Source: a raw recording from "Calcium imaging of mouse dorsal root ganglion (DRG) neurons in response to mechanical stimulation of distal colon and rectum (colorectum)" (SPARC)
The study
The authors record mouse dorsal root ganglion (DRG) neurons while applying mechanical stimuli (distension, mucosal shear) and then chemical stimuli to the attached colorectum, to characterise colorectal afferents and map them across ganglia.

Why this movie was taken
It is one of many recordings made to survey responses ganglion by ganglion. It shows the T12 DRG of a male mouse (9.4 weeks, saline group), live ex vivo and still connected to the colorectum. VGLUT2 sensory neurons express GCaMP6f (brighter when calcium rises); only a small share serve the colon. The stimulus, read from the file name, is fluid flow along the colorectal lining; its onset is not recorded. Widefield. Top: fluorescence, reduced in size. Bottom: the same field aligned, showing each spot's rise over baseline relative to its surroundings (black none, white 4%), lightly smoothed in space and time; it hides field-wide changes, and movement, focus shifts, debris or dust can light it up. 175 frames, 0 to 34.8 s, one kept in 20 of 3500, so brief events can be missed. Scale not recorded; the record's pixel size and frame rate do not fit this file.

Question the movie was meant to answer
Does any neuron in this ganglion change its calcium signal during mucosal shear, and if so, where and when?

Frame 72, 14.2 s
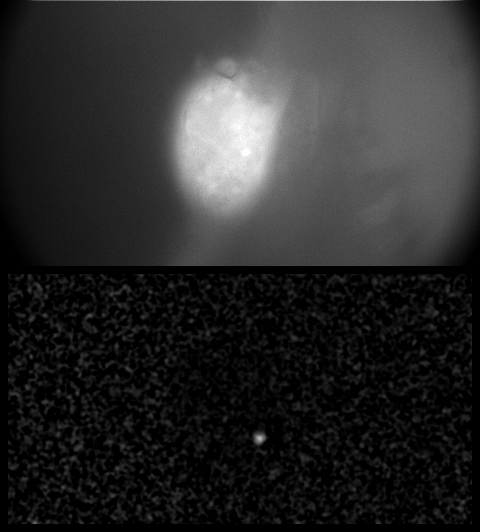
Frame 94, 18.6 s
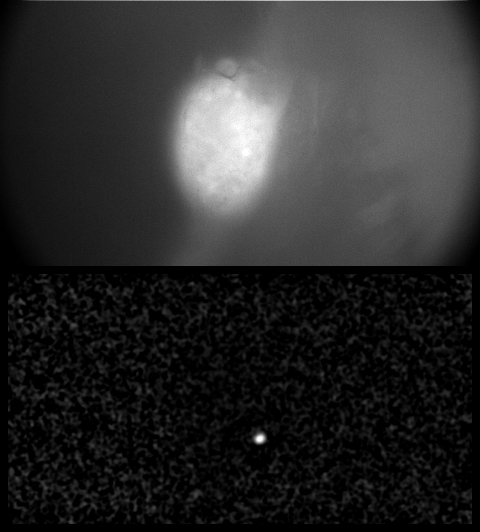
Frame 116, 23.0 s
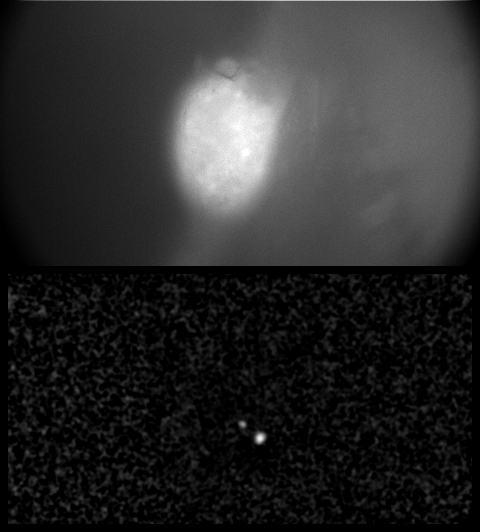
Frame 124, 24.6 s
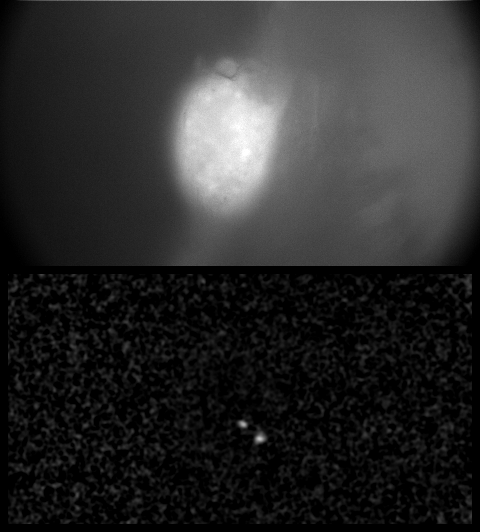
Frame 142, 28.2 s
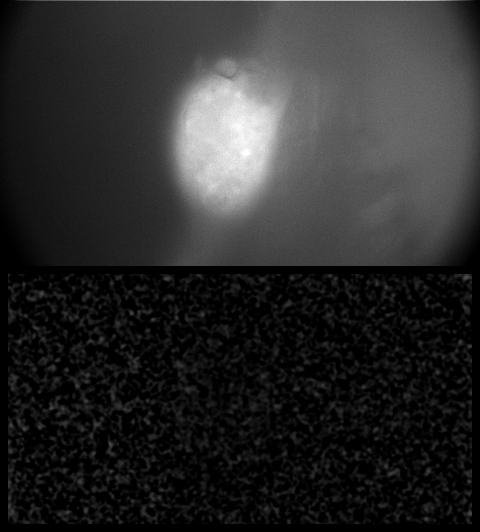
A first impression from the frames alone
One neuron holds raised calcium for over ten seconds, with an early peak, uneven plateau, rebound and roughly two-second shut-off. Seen: B is absent at 13.4 s, rises over about 2 s to 6-7% near 15.6-16.0 s, holds near 5%, dips at about 21.2-21.4 s, rebounds by 22.4-22.8 s and is near baseline by 27.0 s. Neighbours and rim do not follow it. Inference: the fast final clearance means one burst could not have held the signal up, so calcium entry continued, probably through sustained, slowing firing. Established: mucosal afferents in the mouse splanchnic supply are rare, usually silent at rest, and answer stroking with brief bursts [PMC6288476]. If shear drives B, a ten-second response would be unexpected for that class and would suggest a stretch-sensitive, mixed or chemosensitive afferent. If shear does not, B is spontaneously active. Long rises also occur in other T12 recordings from this mouse, so the pattern is not specific to flow.

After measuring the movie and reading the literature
One ganglion neuron held high calcium twelve seconds
One nerve cell in a mouse ganglion raised its calcium signal for about twelve seconds in a recording labelled as fluid flow along the colon lining, but the same cell also rose in a second recording labelled as a different stimulus, so the rise cannot be credited to the flow.

What cannot be tested comes first. No stimulus log, unstimulated recording, nerve block or electrical recording exists here, so cause and spiking are inferred. The complete twelve-second rise is one event in one cell.

That event is real. Neuron B is silent for 13.6 s, climbs within about two seconds to 7% above baseline, holds near 5%, and is back near baseline by 27 s. Random positions in the same ganglion never exceed 0.3%, and six choices of measuring region give the same duration. The blob is round and soma-sized, drift is at most about 0.1 pixel, and nothing saturates at B. It is present in the plain fluorescence, so the difference display did not create it; thinning of frames could distort only its fine structure.

Two details change. The ending is a decline over about four seconds, with a time constant of 1.0-1.7 s depending on region, slower than neighbour A's. The plateau does fluctuate more than any of 203 null positions, but the named dip and rebound are not distinct from its other wobbles.

The inference of continuing calcium entry survives: a single burst decaying at the observed rate would have left 0.2% at 21 s, not 5%. Fused spike trains are known to do this in these neurons, but spikes were not seen.

The weak part is shear. B rises in 2 of 2 opened recordings of this field; the second is labelled distension by its file name, starts at 28.4 s and is cut off by the file end. A also bursts in both, with no fixed timing to B. Neither recording shows the movement the authors describe as usual. Long rises also occur at 2 of 12 and 6 of 11 active sites in two recordings of a different-looking T12 field, but in none of three other opened movies. A shear-only mucosal afferent is therefore unlikely. Bouts unrelated to flow (about 55%) and a stretch-responsive or mixed afferent (about 38%) both remain. Against my preferred reading, B fires only once per file, and its slow fading would also suit an adapting evoked response.

The first reader's citation on mucosal afferents is accurate, though the same review says mixed afferents are absent from the splanchnic supply. The nearest paper, PMC7991386, already describes unresolved fast spiking under distension and classes thoracolumbar cells by both stimuli. What is left is one example of a sustained time course, which its 0.3 Hz filter for shear data would tend to hide (inference).

Verdict: a genuine, ordinary response, seen again in the same cell, not specific to flow.

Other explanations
Shares with the 55% above for cause.
1. Stretch-sensitive or muscular-mucosal colorectal afferent driven by both stimuli: about 38%. For: B is active in 2 of 2 files, with different stimulus labels; a high-threshold cell in a 5-s-step protocol could start late in lyr1_3. Against: no stimulus clock; onsets differ by 14.6 s.
2. Mucosal-only afferent answering shear: under 5%. By the authors' rule it must not respond to distension, yet B rises in lyr1_3; that file's label is inferred from its name.
3. Artefact of focus, motion, dust or illumination: under 3%.
For mechanism, separately:
4. Single burst with slow clearance: about 5%; predictions fail.
5. Internal calcium release or plateau depolarisation without repeated spikes: about 7%; not testable at 5 frames/s.
6. Bleed from A: under 2%. A is 21 px away and quiet from 10 to 21 s; residual correlation with B is 0.16.

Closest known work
Nearest: PMC7991386 (opened). Same mouse line, preparation, stimuli and ganglion levels; unresolved fast spiking under distension; classes defined by response to both stimuli. Differs: the text read does not follow one named neuron through paired files. Left as new: one example of a sustained time course, n = 1 cell.
PMC6513768 (opened, passages): same group, L5-S1, 100 frames/s for 27 s, raised fused signal at 8 Hz, cells answering both stimuli. Differs: not T12.
PMC6288476 (opened, passages): mucosal afferents are silent at rest, burst briefly and make up 4% of mechanosensitive or 1% of all splanchnic afferents. It also says muscular-mucosal afferents are absent from the splanchnic supply, which tells against the 'mixed' label.
PMC11017743 (opened, passages): spontaneous DRG calcium activity silenced by nerve block. Differs: in vivo L4, inflamed paw, GCaMP6s.
PMC11452489 (abstract only): plateau depolarisations in spontaneously active cultured neurons.

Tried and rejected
Motion and focus; registration returned 0.16, 0.34 and 1.84 px for imposed 0.2, 0.5 and 2 px, so it under-reads small shifts but sees large ones. Sharpness including cells rose at 14-25 s; this vanished when cells were masked, so it gives no stimulus clock. Tissue movement as a clock: at most 0.4 px in six movies. Random-position nulls. Region choice: tau varies 1.0-1.7 s, duration does not. Single-burst prediction. Linking A to B: both on in 15 frames of this movie but 1 of lyr1_3, so no fixed coupling.
Results against my reading: no long run in 0 of 1 other-animal shear movie; lyr1_3's rise is censored; B fires once per file, at a time compatible with a stimulus; the plateau itself fades slowly (apparent tau 18.7 s), which an adapting evoked response would also give. Matching lyr1_2_Pos1 to this field by rotation gave an invalid correlation above 1, so I rely on its different outline; lyr1_3 matches at high-pass r 0.99.
Time scale: the source paper states 50 frames/s, the record 60, the file implies 100 (as in PMC6513768). All durations would stretch together.

